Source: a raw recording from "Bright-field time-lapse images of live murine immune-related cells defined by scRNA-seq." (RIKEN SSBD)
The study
The depositors filmed single live mouse cells, then isolated each with an automated cell picker and assigned its type by single-cell RNA sequencing. One set covers three cell lines (T cell, leukemia, hematopoietic progenitor), apparently imaged as a mixture (inferred from the file name); another covers primary blood CD4+ T, CD8+ T and B cells.

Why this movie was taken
It is one of many recordings made to pair label-free images with sequencing-defined cell types, and was not chosen for any event. This cell was assigned to the leukemia line. No treatment, stimulus or control is recorded; medium, temperature and substrate are unknown. Greyscale bright field, one focal plane, 20x objective; brightness is optical contrast and depends on focus, not a reporter. 30 frames, 1 min apart, 0 to 29 min. The field is 32 x 32 µm, enlarged 4x (0.08 µm per pixel as shown; original 0.32), with one fixed contrast and no frames dropped or averaged. The crop appears re-centred on the cell in each frame (inferred), so travel across the dish cannot be read; any other cell in view is of unknown type.

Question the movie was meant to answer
What do the shape, outline and internal texture of this cell look like over 29 min, and do they change?

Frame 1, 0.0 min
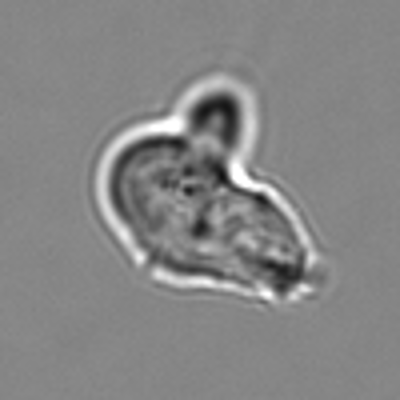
This is a single living mouse leukemia cell, a blood-lineage cell filmed without labels, so contrast comes from how its membrane, nucleus and organelles bend light. Beneath the plasma membrane lies a thin actin cortex that myosin II keeps under tension. In other leukocytes, local actin growth pushes out lamellar protrusions, while cortex that weakens or detaches lets internal pressure inflate blebs; contraction at the rear can gather a narrow tail, the uropod. The recording applies no known stimulus, so it probes what shape and internal organisation this cell adopts unprompted, and how quickly they change over 29 min.

The cell is already out of the rounded resting form: its body is elongated, about 20 µm by 11 µm, broad and smooth at one end and tapering at the other. From its flank rises a rounded lobe about 5 µm wide, joined through a constricted base and nearly free of the granular texture filling the body. That suggests a bleb or blunt pseudopod that organelles have not entered, though one frame cannot exclude an attached fragment. The tapered end, with its dense, irregular tip, may be a uropod or an adhesion point. Dark granules in the body are probably vesicles or other organelles; no nuclear boundary is clear.

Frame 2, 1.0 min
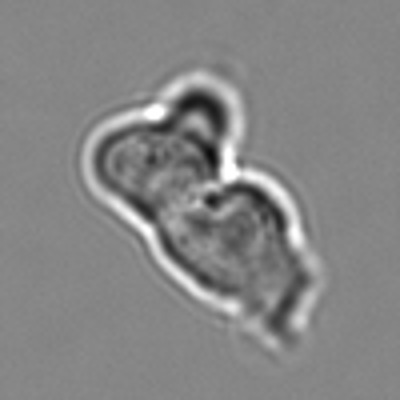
The leukemia cell is reorganising its cortex within a single minute, gathering a waist across its middle while the side lobe merges into the forward half. The notch beside the lobe has deepened and the opposite flank has turned inward, narrowing the body there from roughly 9–10 to 7 µm. Actomyosin tension around the waist probably drives this, though bulging on both sides of a passive neck would look similar. Migrating leukocytes often form such a waist; one furrow is not enough to suggest division.

The lobe's base has widened from about 5 to 7 µm, and granular cytoplasm now reaches up beneath its clear cap. That continuity makes an attached fragment less likely and favours a bleb or blunt pseudopod that the body is filling or taking back. The dark arc below the cap could be remaining cortex or an organelle edge. The tapered end has opened into a wider, ragged, squared margin, which fits a tail spreading or still gripping the dish better than a tightly gathered uropod.

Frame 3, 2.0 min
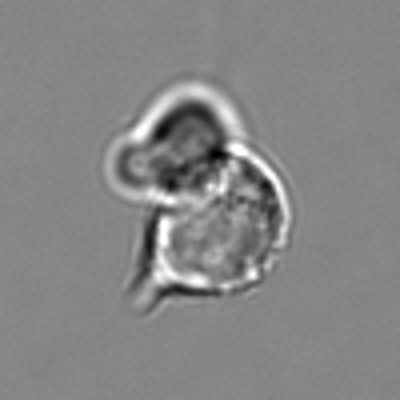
The leukemia cell is contracting out of its elongated shape. Its overall length falls by about a fifth, from roughly 23 to 18 µm, and the rear half rounds into a body about 10–11 µm across. Contracting cortex plus loss of grip at the ragged tail would explain this speed, though rolling or tilting could foreshorten the cell. The lower margin's reversed contrast suggests that it lies at a different height from the lobes.

The side lobe now forms a cap about 8 µm wide containing faint texture, which supports cytoplasm filling it rather than simple retraction. The broad front end has apparently shrunk to a smooth lobe about 4 µm wide, possibly a bleb, but one-minute gaps leave these identities uncertain. Granules crowd where cap and body meet, perhaps as contents squeeze through the neck.

The squared tail has rounded off, and a thin, tapering extension projects from the opposite lower corner. It may be a retraction fibre or a repositioned uropod, so the earlier tail was not a stable anchor.

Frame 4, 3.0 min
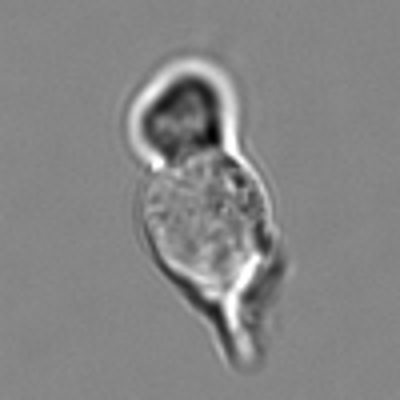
The leukemia cell is re-elongating along a single axis, so the shortening at 2 min was a passing fold or contraction rather than a return to the rounded form. Lobe, body and tail now line up over about 23–24 µm. The small side lobe is no longer separate, and the deep notch beneath it has opened out, probably as its contents merged into the cap or body.

The cap is now a knob about 6 µm wide on a neck of 4–5 µm, with the coarse granules left behind along one flank of the body. Cortical tension at the neck could hold organelles back while cytoplasm passes. The knob's heavy rim suggests it sits at a different height, perhaps lifted off the dish. The mottled, rounded body may hold the nucleus, but no envelope is resolved.

The tail is a tapering stalk about 5–6 µm long, flanked by a faint sheet, perhaps thin membrane still adhering. This hand-mirror shape resembles leukocyte front–rear polarity, although direction of travel cannot be read.

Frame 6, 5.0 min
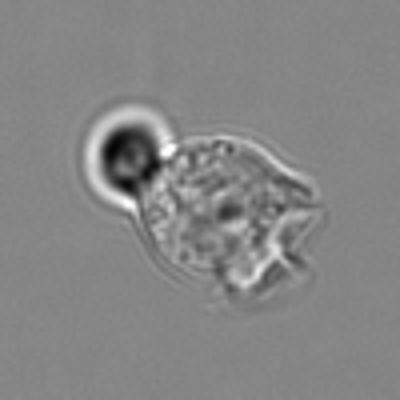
The leukemia cell is trading its narrow tail stalk for a broad, thin spread margin, while the knob at the other end shrinks and rounds up. By 4 min the stalk has given way to a faint, ridged sheet. By 5 min this sheet has sharp corners and folds, resembling actin-driven ruffles or veils, though membrane stretched between adhesion points and pulling back could look similar.

The knob narrows only slightly, from about 6.5 to 5.5–6 µm, but it also shortens, so its projected area falls by roughly a quarter; it keeps its heavy rim and pinched neck. Cortical contraction may be squeezing cytoplasm from knob to body. The body's sharper granules fit flattening onto the dish, or merely a focus change; a dark spot about 2 µm wide could be a nucleolus or vacuole.

My earlier front–rear reading may be reversed: in other leukocytes the uropod is often a raised knob and the front a ruffling sheet. The long axis has also swung by nearly 50°, mostly by 4 min, so the cell has turned or re-anchored.

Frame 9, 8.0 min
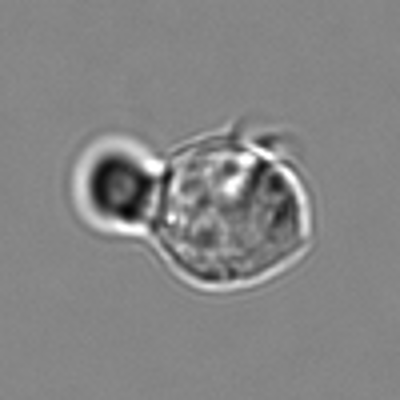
The leukemia cell is remodelling its body and thin sheet while the knob holds almost steady. The sheet gathers into a pointed tuft at 6 min, becomes a blunt ruffled rim by 7 min, and by 8 min is largely replaced by a smooth edge with one corner and a small flap on the flank. Such rapid turnover favours short-lived actin ruffles folding back over membrane held by a few fixed anchors, though retraction of loosely attached membrane remains possible.

The body is now a compact round mass about 12 µm across, probably because cortical tension rounds it as the sheet withdraws. The knob stays about 5–5.5 µm wide with almost the same projected area as at 5 min, so the draining I proposed then has not continued. A straight dark line now crosses its neck, perhaps a cortical band or membrane fold keeping granules out. The outline remains continuous there, so this is not evidence of separation.

The dark spot at 5 min gives way to a ring-like texture at 6 min and neither persists, which weakens the nucleolus reading.

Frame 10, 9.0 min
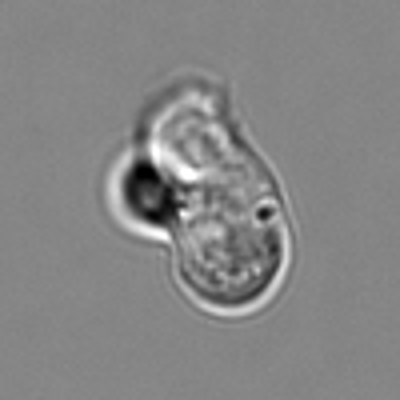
The leukemia cell breaks out of its compact form and pushes out a new lobe beside the knob, at roughly a right angle to the old knob–body axis. In one minute the 12 µm round mass becomes an elongated body about 20 µm by 10 µm. The lobe carries mottled cytoplasm and a hazy margin 1–2 µm wide, which suggests an actin-rich protrusion, though pressure-driven flow through weakened cortex could also be this fast. A curved ridge at its base may be a membrane fold, or the lobe's edge overlapping the body.

The knob keeps roughly its size but now sits on the flank with a broader junction, which weakens my reading of it as a rear uropod. The straight line across its neck has become irregular, so it was probably a transient fold rather than a stable barrier.

A sharp dark spot about 1.3 µm wide, ringed by a halo, appears near the opposite flank. It may be a vacuole, perhaps a macropinosome left by ruffling, or a granule coming into focus.

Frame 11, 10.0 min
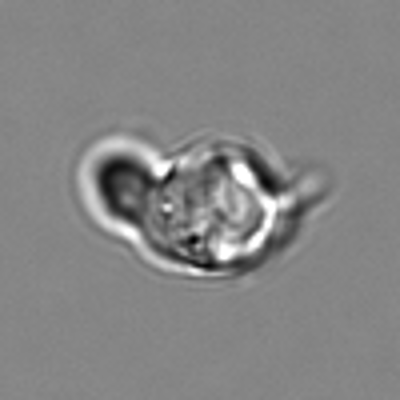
The leukemia cell has pulled its elongated body back into a compact mass about 12–13 µm by 11 µm within a minute, so the lobe extended by 9 min did not become a stable front. Cortical actomyosin contraction, with loss of grip, probably drove this; the smaller footprint implies a thicker or tilted cell rather than lost volume.

The knob has lengthened slightly and again sits at one end of the long axis. Its interior grades into the body through a broad junction, notched on one side, so cytoplasm is probably continuous there. At the opposite end, a thin margin carries a new narrow projection about 3–4 µm long, perhaps a retraction fibre or a small ruffle seen edge-on.

This restores the knob–body–tail layout of 3 min, suggesting a recurring axis, though a turn of the cell could contribute. A thick curved ridge now faces the thin margin, probably a folded ruffle or the body's step down to it. A small dark spot remains, now without its clear halo, possibly the same vacuole or granule.

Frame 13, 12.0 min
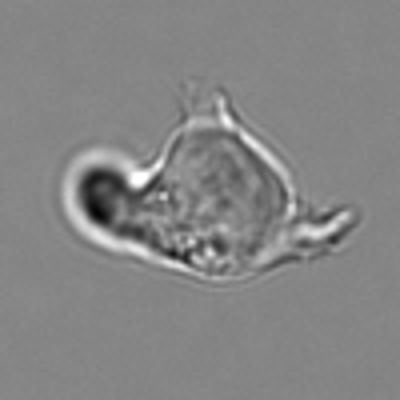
The leukemia cell spreads into a smooth disc and then becomes angular, while its knob persists. By 11 min the tail projection and thick ridge are gone and the body is about 12 by 13 µm, so that ridge was a transient fold or step, probably flattened as the body spread. By 12 min the body has two corners: one bears a spike and faint fibres 2–3 µm long, and the other a ruffled projection about 5 µm long opposite the knob. Straight to concave edges between them suggest taut cortex strung between adhesions. The projections could be new actin growth or retraction fibres left as the margin withdrew; re-centring hides which.

Coarse granules gather along the knob side and one flank, beside a smoother oval region that may be the nucleus. In migrating leukocytes, organelles often cluster behind the nucleus near the uropod, so this partly revives the uropod reading I weakened at 9 min. The knob is the lasting feature; the opposite side is repeatedly rebuilt.

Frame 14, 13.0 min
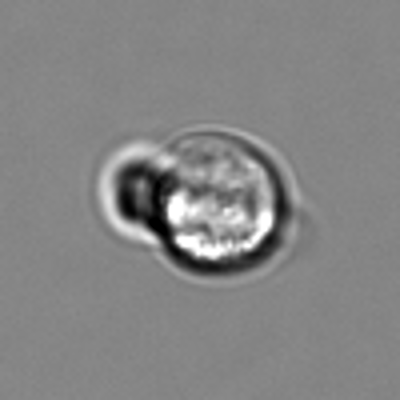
The leukemia cell lets go of its angular, stretched shape and rounds up within a minute, shortening from about 24 to 16 µm. Both corner projections are lost and the concave edges between them now bulge outward, which supports the 12 min reading of taut cortex held between adhesions. Probably those adhesions failed and cortical actomyosin tension pulled the body toward a sphere. A faint wisp remains where the ruffled projection stood, perhaps a leftover retraction fibre or thin membrane.

The body, about 11–12 µm across, now has a heavy dark rim and intensely bright patches inside, as expected if a thicker, rounder cell bends light like a lens, though a focus shift could add to this. That contrast hides the granule cluster and presumed nucleus, so their positions cannot be followed.

The knob stays about 5–6 µm wide but sits tight against the body, its neck shortened or partly overlapped. It outlasts yet another collapse of the opposite side, so it does not depend on the spread margin. The dark band between them may be a cleft or an edge effect, not evidence of division.

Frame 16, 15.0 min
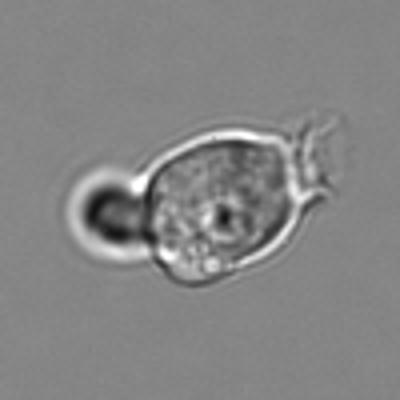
The leukemia cell rebuilds its spread side opposite the knob, so rounding up at 13 min was a reset that kept the same axis. At 14 min it is still compact, about 17 µm long, but the heavy rim has gone and coarse contrast fills the body, probably as the body changes height or resettles on the dish. The fast phase follows: by 15 min the cell reaches about 22 µm, with a ridged sheet 3–4 µm long and pointed corners. New actin-driven ruffles are likely, because this margin had been almost lost, though membrane caught on adhesions could look similar.

Granules again lie toward the knob and along one flank, with smoother cytoplasm nearer the sheet, as at 12 min. Organelle polarity therefore probably survived rounding, favouring the uropod reading of the knob. A smooth flank bulge beside the neck may be a shallow bleb. A dark spot about 1.3 µm wide, again haloed, could be a vacuole, granule or nucleolus.

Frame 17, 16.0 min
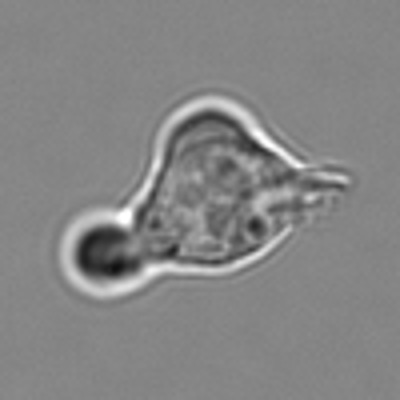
The leukemia cell swaps a bulge on one flank for a larger one on the other, while its knob and spread margin stay at opposite ends. The shallow bulge beside the neck is gone, leaving a taut, nearly straight edge. A rounded lobe about 7 µm wide now rises from the opposite flank, making the body roughly triangular. Cortical tension along the straight side may have pushed cytoplasm across. A thin arc about 2–3 µm inside the lobe's edge encloses a smoother cap, resembling old cortex beneath a bleb, though it could be a membrane fold or nuclear edge.

The ridged sheet gathers into a tapered bundle with a stiff-looking spike, probably ruffles folding together or a margin pulling back on adhesions.

The dark band across the knob's base has opened and texture extends into the neck, supporting cytoplasmic continuity. Granules look less clustered, which weakens my 15 min case for stable organelle polarity. A dark spot lies about 3 µm farther from the knob, if it is the same one.

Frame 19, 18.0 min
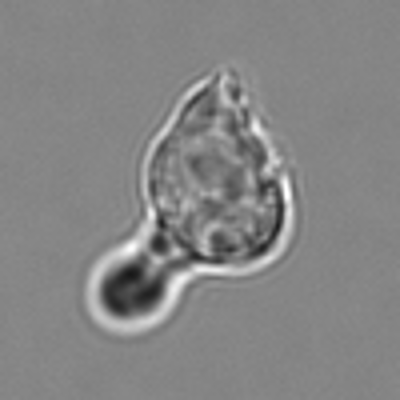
The leukemia cell takes down one spread margin and builds another in a new direction, while the knob persists. By 17 min the flank lobe and spiky bundle have been absorbed into a nearly round body about 12 µm across, edged opposite the knob by a thin fringe and an inner ridge. By 18 min the body is a teardrop about 16 µm long, with a pointed tip and a ragged flank. The line from knob to tip has swung by roughly 50°, more than the knob–body axis has turned, so the margin probably shifted around the body. New actin ruffles are likely, though retraction toward a remaining adhesion could also draw out a point.

A dark body about 1.3 µm wide now sits in the neck at both 17 and 18 min. It is probably the vesicle or granule seen just inside the body at 16 min, so organelles can enter the neck, weakening my view of it as a strict barrier. A curved dark line beside it bounds the main body, perhaps cortex, a fold or the nuclear edge.

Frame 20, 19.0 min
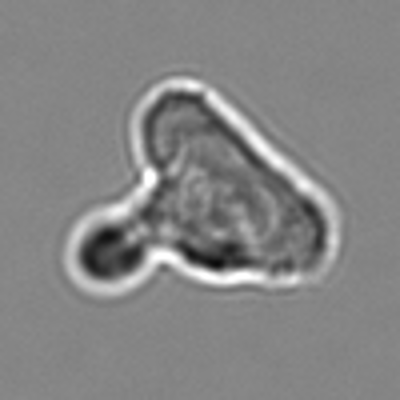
The leukemia cell abandons its pointed front within a minute and pushes cytoplasm into two blunt lobes, one on each side of the knob–body axis. Each is about 6–7 µm wide, and they span roughly 20 µm. The tip and ragged flank of 18 min are gone, replaced by a smooth, nearly straight edge joining the lobes, probably cortex pulled taut between them. Migrating leukocytes often split a front into competing protrusions, but cortical contraction squeezing the middle could produce the same form.

The lobes are smoother inside than the granule-filled centre and lack ruffles, so pressure-driven flow seems likely, with actin growth also possible. A fold or remnant of cortex marks the base of the lobe beside the sharp notch.

The knob persists, about 5 µm wide. The curved boundary at its neck has disappeared and mottled texture runs into it, so that line was transient, more likely a fold or shifting cortex than a fixed barrier. The dark body in the neck can no longer be identified.

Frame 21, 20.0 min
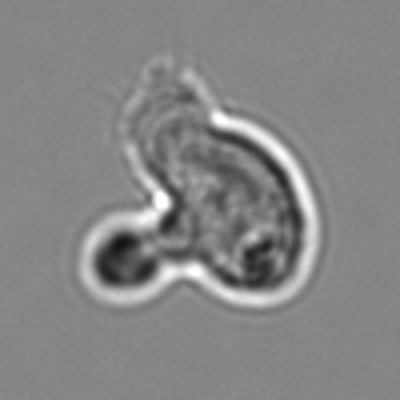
The leukemia cell resolves its two competing lobes in favour of one. The lobe beside the sharp notch thins into a ridged sheet reaching about 5 µm beyond the thick body, while the other rounds into a smooth body about 12–14 µm across. The sheet's faint, folded, ragged margin suggests actin-driven ruffling. My pressure-flow reading at 19 min therefore fits this lobe less well, unless flow came first and actin followed. The straight edge between the lobes now bulges outward, ending in a kink where body meets sheet, as if tension between the lobes was released.

A dark granular cluster about 3 µm across appears in the rounded lobe, roughly opposite the sheet. It may be organelles gathering behind the new front, though a height or focus change could also reveal them. The knob persists on a neck of about 3 µm, but the sheet points nearly at right angles to the knob–body axis. This weakens the idea that the knob fixes the rear: the protrusive side can reorient independently.

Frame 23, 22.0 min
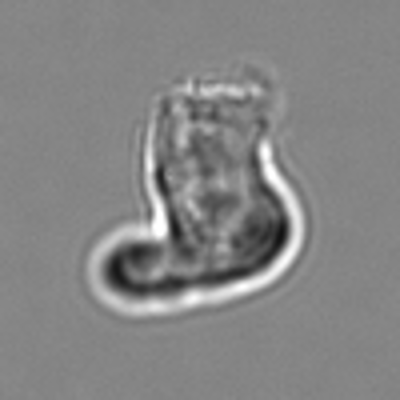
The leukemia cell turns its thin sheet into a broad, cytoplasm-filled front and begins merging its knob into the rear. At 21 min the ragged sheet is a smooth-edged lobe with mottled contents. By 22 min it is a column about 8–9 µm wide, ending in a ruffled margin about 7 µm across, set nearly at right angles to the knob. Cytoplasm probably followed the sheet forward, then actin rebuilt ruffles at its edge, although a height change could also alter the margin's appearance.

The notch on the knob's outer side shallows at 21 min and is gone by 22 min, leaving one smooth, nearly straight rear edge, while the notch facing the column stays sharp. Cortical tension along that edge may have straightened it, or cytoplasm may have widened the neck. The knob's constriction is therefore less permanent than I implied.

The dark granular cluster breaks into spots at 21 min, but at 22 min a broad dark patch about 3 µm wide again fills the rounded corner behind the column. Organelles may therefore still be gathered there, although the patch lies within about 2 µm of the thick edge, which could itself darken it.

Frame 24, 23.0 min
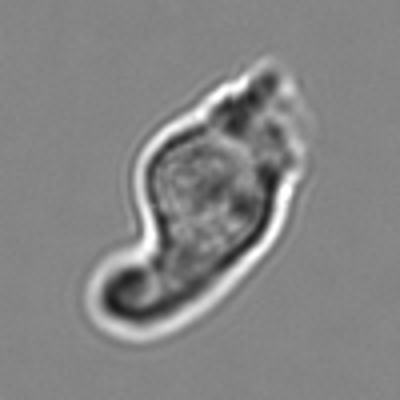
The leukemia cell straightens from an L-shape into a single axis, bringing its active front nearly opposite the knob again. The rounded corner of the body flattens into a long, smooth flank, and the cell now spans about 24 µm. Cortical tension along that flank probably drew in the corner while the front pulled or re-anchored, though the cell turning on the dish could contribute. The 20 min reorientation was therefore a temporary departure from the knob–front axis, which modestly revives the uropod reading.

The even ruffled edge of the column becomes a ragged, angular margin with coarse dark patches behind it, probably folded ruffles, though organelles moving forward are possible. Behind them, a pale arc bounds a finely mottled, rounded region about 8 µm across. This is a candidate nucleus, but the arc could be where the thick body steps down to the front.

The knob stays about 5–6 µm wide. Its outer side still runs smoothly into the flank and only the inner notch remains, so its merger has stalled.

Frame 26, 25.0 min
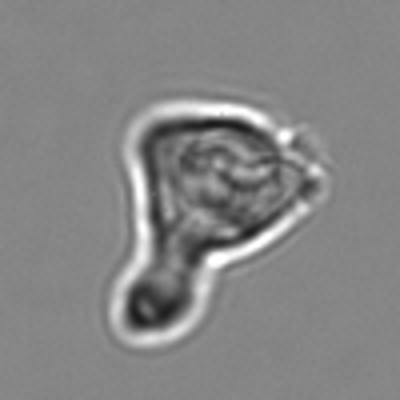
The leukemia cell rounds up its body, moves its ruffling front and frees its knob again, reversing the merger that began at 21–22 min. At 24 min the body is a broad oval and the ragged front has become a low ruffled rim beside a blunt corner. By 25 min that rim is a smooth, taut edge, and a small ruffled tip, about 4–5 µm across, sits roughly 80–90° around the body. The knob–body axis has barely turned in that minute, so the margin itself relocated, probably through new actin growth as the old rim retracted.

The notch returns on the knob's outer side at 24 min and is sharp by 25 min, while the formerly notched side straightens. Cortical tension has probably shifted across the neck, now a stalk about 4 µm wide.

Winding ridges replace the pale arc, and one runs into the tip. This suggests membrane folds, although a lobed nucleus is possible, and weakens my 23 min nuclear reading. The dark spot near the flank at 24 min is no longer identifiable.

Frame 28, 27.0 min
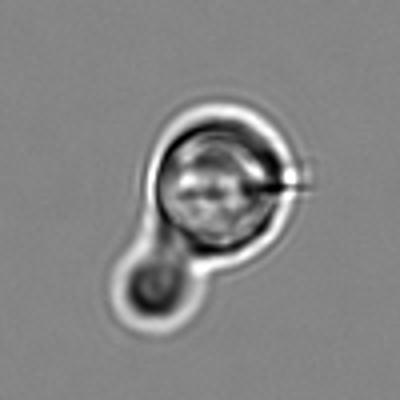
The leukemia cell first points its front away from the knob, then abandons it and rounds up, as it did at 13 min. At 26 min the body is a broad oval whose small ruffled tip has moved around to lie nearly opposite the knob, leaving only a blunt corner on the old flank. By 27 min the ruffles are gone and the body is nearly circular, about 10–11 µm across. Failed adhesions and cortical actomyosin tension probably drove this fast phase.

A dark radial streak with a fine spike now crosses the margin near that former corner. It may be a retraction fibre and membrane fold held by a last anchor, rather than new growth. The winding ridges vanished by 26 min, supporting transient folds. The dark central bar at 27 min is not evidence of a mitotic plate, because a thicker, rounder cell distorts its internal contrast.

The knob stays about 5 µm wide on a narrow neck, again outlasting a collapsed front.

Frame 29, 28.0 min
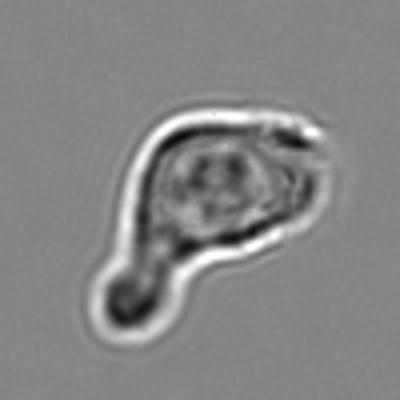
The leukemia cell leaves its rounded state and rebuilds a front within a minute, lengthening from about 20 to 23 µm, much as it re-spread after rounding at 13 min. The body now tapers to a ragged margin about 5–6 µm wide, with fine ridges and a dark wedge at one corner; this margin lies about 40° off the line running from the knob through the body. It arises close to where the streak and spike stood, so the site I called a last anchor may have seeded new actin ruffling, although a small turn of the cell could also align them.

One flank is drawn nearly straight and the other is concave beside the knob, probably cortex pulled taut between front and rear. The knob stays about 4–4.5 µm wide, while its neck becomes a funnel containing mottled texture, consistent with continuous cytoplasm.

The central bar is gone, supporting an optical origin. A rounded region about 8 µm across, pale-edged with dark clumps, resembles a nucleus with condensed chromatin or nucleoli; this partly revives the 23 min reading.

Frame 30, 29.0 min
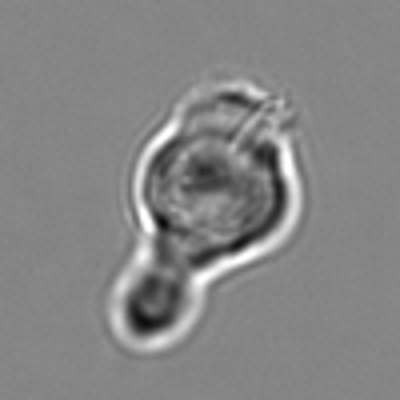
The leukemia cell keeps its length, about 22–23 µm, but moves its front around the body instead of extending it. The tapered margin of 28 min gives way to a rounded body about 11 µm across. It carries a smooth, thin cap about 7 µm wide and a ragged corner with straight ridges 3–4 µm long. The knob-to-front line swings by roughly 30° while the knob–body axis turns only about 10°, so the protrusive site itself probably shifted. The cap may be new actin-driven lamella or a bleb, and the ridges folded ruffles or retraction fibres from the old front.

A notch reappears on the neck's previously straight flank, as at 25 min. The pale-edged round region persists, modestly supporting a nucleus, but its clumps are now one dark patch, so they are not reliable chromatin or nucleoli.

Over 29 min the cell repeatedly rebuilds its front while the knob largely persists. It may be a uropod, but without visible travel this stays unproven. No division is seen.

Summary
The cell balances two opposing activities: protrusion, probably driven by actin and sometimes by pressure, and contraction, probably by a myosin-tensioned cortex pulling against weak adhesions. No molecule was labelled, so these drivers are inferred from shape and speed.

At 0–2 min the cell was lobed and contracting. By 3 min it had a knob, neck, body and tail in line. The knob then stayed recognisable to 29 min, slimming from about 5.5–6 µm at 3–8 min to about 4–4.5 µm by 17 min (briefly wider at 23 min), while the opposite side was rebuilt repeatedly. Thin sheets spread and withdrew at 5–8 min, and a lobe extended at 9 min but was gone by 10 min. The angular, stretched cell of 12 min rounded at 13 min and re-spread by 15 min. Two lobes competed at 19 min; one became a sheet, then a column at right angles to the knob by 22 min. The cell straightened at 23 min, rounded again at 27 min and re-extended at 28 min, and its front shifted at 29 min.

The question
The movie answers clearly for shape and outline: both change markedly, often within a minute. The cell's length ranges from about 16 to 25 µm, and it shifts between lobed (0 min), knob with compact body (8 min), knob with ruffled sheet (15 min), L-shaped (22 min) and knob with capped body (29 min). The knob is the steadiest feature, although it partly merged at 22 min.

It answers only partly for internal texture. Granules, ridges and dark spots change, but height and focus also alter their contrast. The body mostly lacks a strong bright rim from 3 to 14 min, but has one at 0–1 min and from 16 min on, while the knob keeps its rim throughout; the body may have thickened or lifted, or the focal plane shifted. No nucleus is firmly resolved; the rounded region at 28–29 min is the best candidate. These features do not typify the line: of three other leukemia recordings, one has a similar blunt projection opposite a ragged, changing margin, while two stay rounder, about 12–16 µm long, with only small protrusions. A progenitor cell also carries a blunt lobe for its first 16 min, so the knob is not diagnostic.

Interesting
1. The knob outlasts successive fronts. It could be a uropod or a long-lived bleb. Polarised T cells are hand-mirror shaped, with a uropod 3–5 µm long and up to 3 µm wide (PMC2276041), so this knob is rather broad. Its persistence is fairly certain, its identity is not. Uncropped tracking would show whether it trails. CD44 and phosphorylated ERM proteins alone would not decide, because they also mark the base of stable leader blebs in melanoma cells (PMC13364714); the microtubule organiser, which lies behind the nucleus in the uropod of migrating T cells (PMC2808253), with live actin and myosin reporters, would help.

2. The cell rounds at 13 and 27 min, then re-extends on the side away from the knob, though about 40° off that line at 28 min. Polarity may survive loss of the spread margin, although the right-angled front at 22 min shows the axis is not fixed. I am moderately confident in the shapes, but two episodes establish no rhythm. Longer recordings of many cells, with myosin or Arp2/3 inhibition, would test this.

3. The neck is narrow, widens and narrows again (20, 22, 29 min), and coarse granules mostly stay in the body. Cortical tension may act as an adjustable gate, but a dark body in the neck at 17–18 min argues against a strict barrier. My confidence is low; organelle dyes with three-dimensional imaging, or photobleaching a cytosolic label in the knob, would test it.

